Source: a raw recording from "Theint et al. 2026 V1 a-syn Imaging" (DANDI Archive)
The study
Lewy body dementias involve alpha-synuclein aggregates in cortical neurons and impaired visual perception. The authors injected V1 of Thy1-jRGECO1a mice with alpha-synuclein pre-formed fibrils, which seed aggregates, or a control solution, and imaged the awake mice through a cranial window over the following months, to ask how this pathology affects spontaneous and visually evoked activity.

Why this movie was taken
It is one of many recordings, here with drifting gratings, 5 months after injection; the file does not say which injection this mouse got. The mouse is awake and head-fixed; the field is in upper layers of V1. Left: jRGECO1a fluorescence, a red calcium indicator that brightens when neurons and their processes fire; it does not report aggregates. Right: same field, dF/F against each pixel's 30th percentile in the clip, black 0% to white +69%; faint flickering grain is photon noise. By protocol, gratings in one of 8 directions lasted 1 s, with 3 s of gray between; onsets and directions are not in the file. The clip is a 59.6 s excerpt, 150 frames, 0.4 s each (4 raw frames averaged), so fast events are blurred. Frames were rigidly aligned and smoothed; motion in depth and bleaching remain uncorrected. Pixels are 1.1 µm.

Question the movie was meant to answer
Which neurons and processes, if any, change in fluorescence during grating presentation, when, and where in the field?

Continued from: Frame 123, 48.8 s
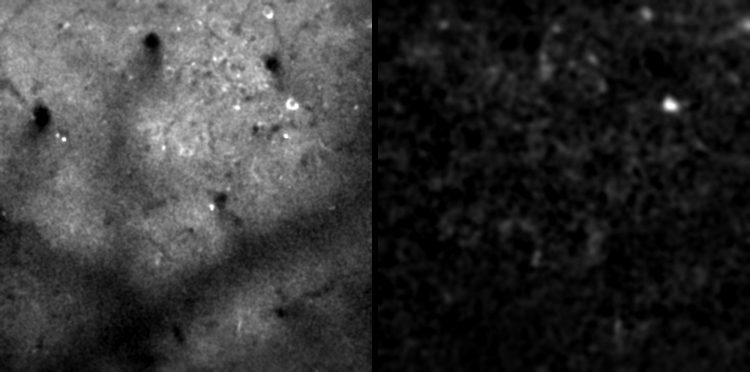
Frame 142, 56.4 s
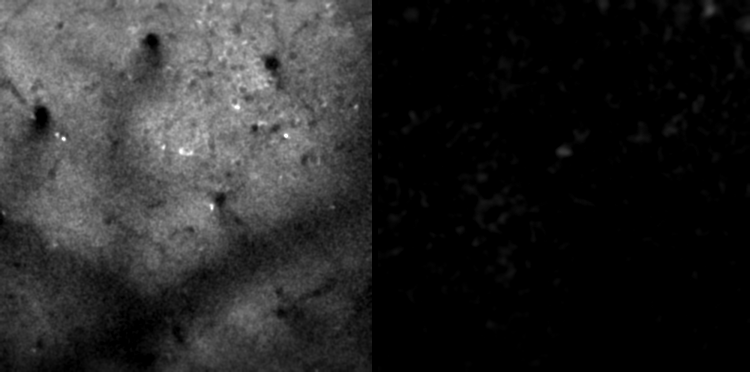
The local network passes from a few active cell bodies to a grating-timed broad rise and then a prolonged low. At 49.2-49.6 s, while the scheduled neuropil rise continues, a cell at the edge of the upper-right vessel flares beside the still-bright ring-shaped soma; both fall steeply by 50.0 s, compatible with calcium clearance. Other somata then stand out at upper right, lower left and near the center against quiet neuropil, and the lower-left cell's jump at 50.0 s followed by a decay over about a second resembles its event at 8.0 s, so firing is likely.

An elongated soma near the center stays raised from 50.8 to 52.4 s, peaking at 51.6 s, fades during 52.8-53.6 s while its profile remains, and is faint again by 56.4 s. This suggests sustained spiking for nearly two seconds.

From 52.8 to 53.6 s the neuropil rises on schedule, and the branching processes by the vessel shadow and the hooked one light up for the same three frames, so a grating response is likely. From 54.8 to 56.0 s the whole field is low. Persistent specks stay as bright as before, which argues against bleaching and leaves reduced input or a depth change.

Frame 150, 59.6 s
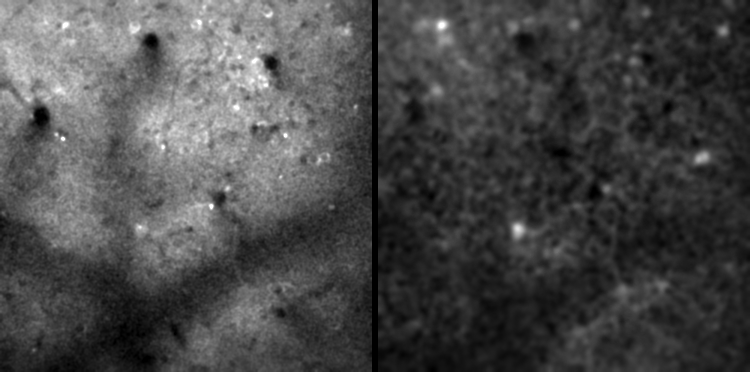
The local network goes through two broad rises separated by a field-wide low. The first, from 56.8 to 57.6 s and mostly left of center, arrives on the grating schedule, lasts its usual three frames, is accompanied briefly by the hooked process, and ends sharply by 58.0 s. It is the last in a run in which every cycle brought some neuropil elevation at the same phase, so a response to gratings is now well supported for the neuropil as a whole. The second rise, at 59.2-59.6 s, comes between gratings and is probably spontaneous or movement-related.

A soma beside the top vessel is raised at 57.6 s, nearly lost by 58.4 s, bright again at 58.8 and 59.2 s and weaker at 59.6 s, while different somata, at upper left and lower left, brighten. The brain shifts sideways by about half a micron between 58.8 and 59.2 s, and vessel outlines match poorly at 59.6 s, so movement contributes to these last changes. Some cells probably fire, but none of them can be assigned to a grating.

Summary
Upper-layer V1 neurons admit calcium when they spike. jRGECO1a reports this in somata and, more diffusely, in the neuropil's dendrites and axons. The neuropil follows the 4 s grating cycle: it is elevated near 0.8-1.6 s and at the same phase of every later cycle (4.8, 8.8, 12.8 s and so on to 56.8 s), usually for about 1.2 s, by about 9% on average, and it ends sharply. Three cycles (8.8, 20.8, 40.8 s) are blurred by activity or movement around them. Extra rises fall between gratings (3.2, 23.2, 30.8, 34.8, 39.6 and 59.2 s), and field-wide lows come near 11.6, 27.6, 44.0 and 55-56 s. Persistent specks do not brighten with the neuropil, and dark vessels change no more at grating onset and offset than at other times, so illumination or depth shifts explain little of the locked rise.

Individual somata fire mostly on their own timing. The strongest candidates are the oval soma below and left of the upper-right vessel (28.4 s and 35.6-39.6 s), the central neuron (34.4-35.6 and 43.2 s), the right-hand ring-shaped soma (15.2, 29.2, 39.6-40.4, 45.6-46.4 and 48.8-49.6 s) and the lower-left cell (8.0 and 50.0 s). Real movement is clear at 40.0 s and near the end.

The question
The movie answers this in part. Onset times are missing, but the neuropil's 4 s rhythm supplies them: gratings probably begin shortly before 0.8 s and every 4 s after. The same rhythm appears in this mouse's other grating recording, and in one from another mouse, but not in two black-screen recordings. The change during gratings is field-wide neuropil elevation, above and below the vessel shadow. Several processes join it, most clearly the hooked one below the shadow, which brightens in nearly every cycle and rarely otherwise. Among somata, one left of center is the best candidate: its bright periods (13.2, 25.2, 28.8 and 45.2 s) all begin in the grating window. Most prominent somata are not locked. A movement or arousal triggered by each grating could still contribute, direction tuning cannot be read without the stimulus list, and nothing can be attributed to alpha-synuclein.

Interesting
1. The hooked process responds in nearly every cycle although direction should vary, so it may be broadly tuned, or signal the stimulus or arousal rather than direction. In other work, V1 neuropil follows gratings more reliably than nearby somata (PMC5519560). Confidence in the locking is high; in its cause, moderate. Stimulus, pupil and running records would test it.

2. The oval soma bursts from 35.6, 36.4 and 38.4 s, too often for every burst to follow a grating onset. It could be a spontaneously bursting or hyperactive neuron; in another study, fibril seeding raised spontaneous activity in somatosensory cortex (PMC8643497). Confidence in firing is fairly high, and in abnormality very low. Known injections and control mice would test it.

3. Compact specks, such as the pair beside the left vessel, persist from 0.0 to 59.6 s while somata come and go. In other work, jRGECO1a accumulates in LAMP-1-positive lysosomes as bright, poorly responsive puncta (PMC4846379), and in Thy1 lines too (PMC6181368); lipofuscin is an alternative. Confidence that they are not simply active somata is high. Emission spectra and post-mortem LAMP1 and phospho-synuclein staining, compared with controls, would help.

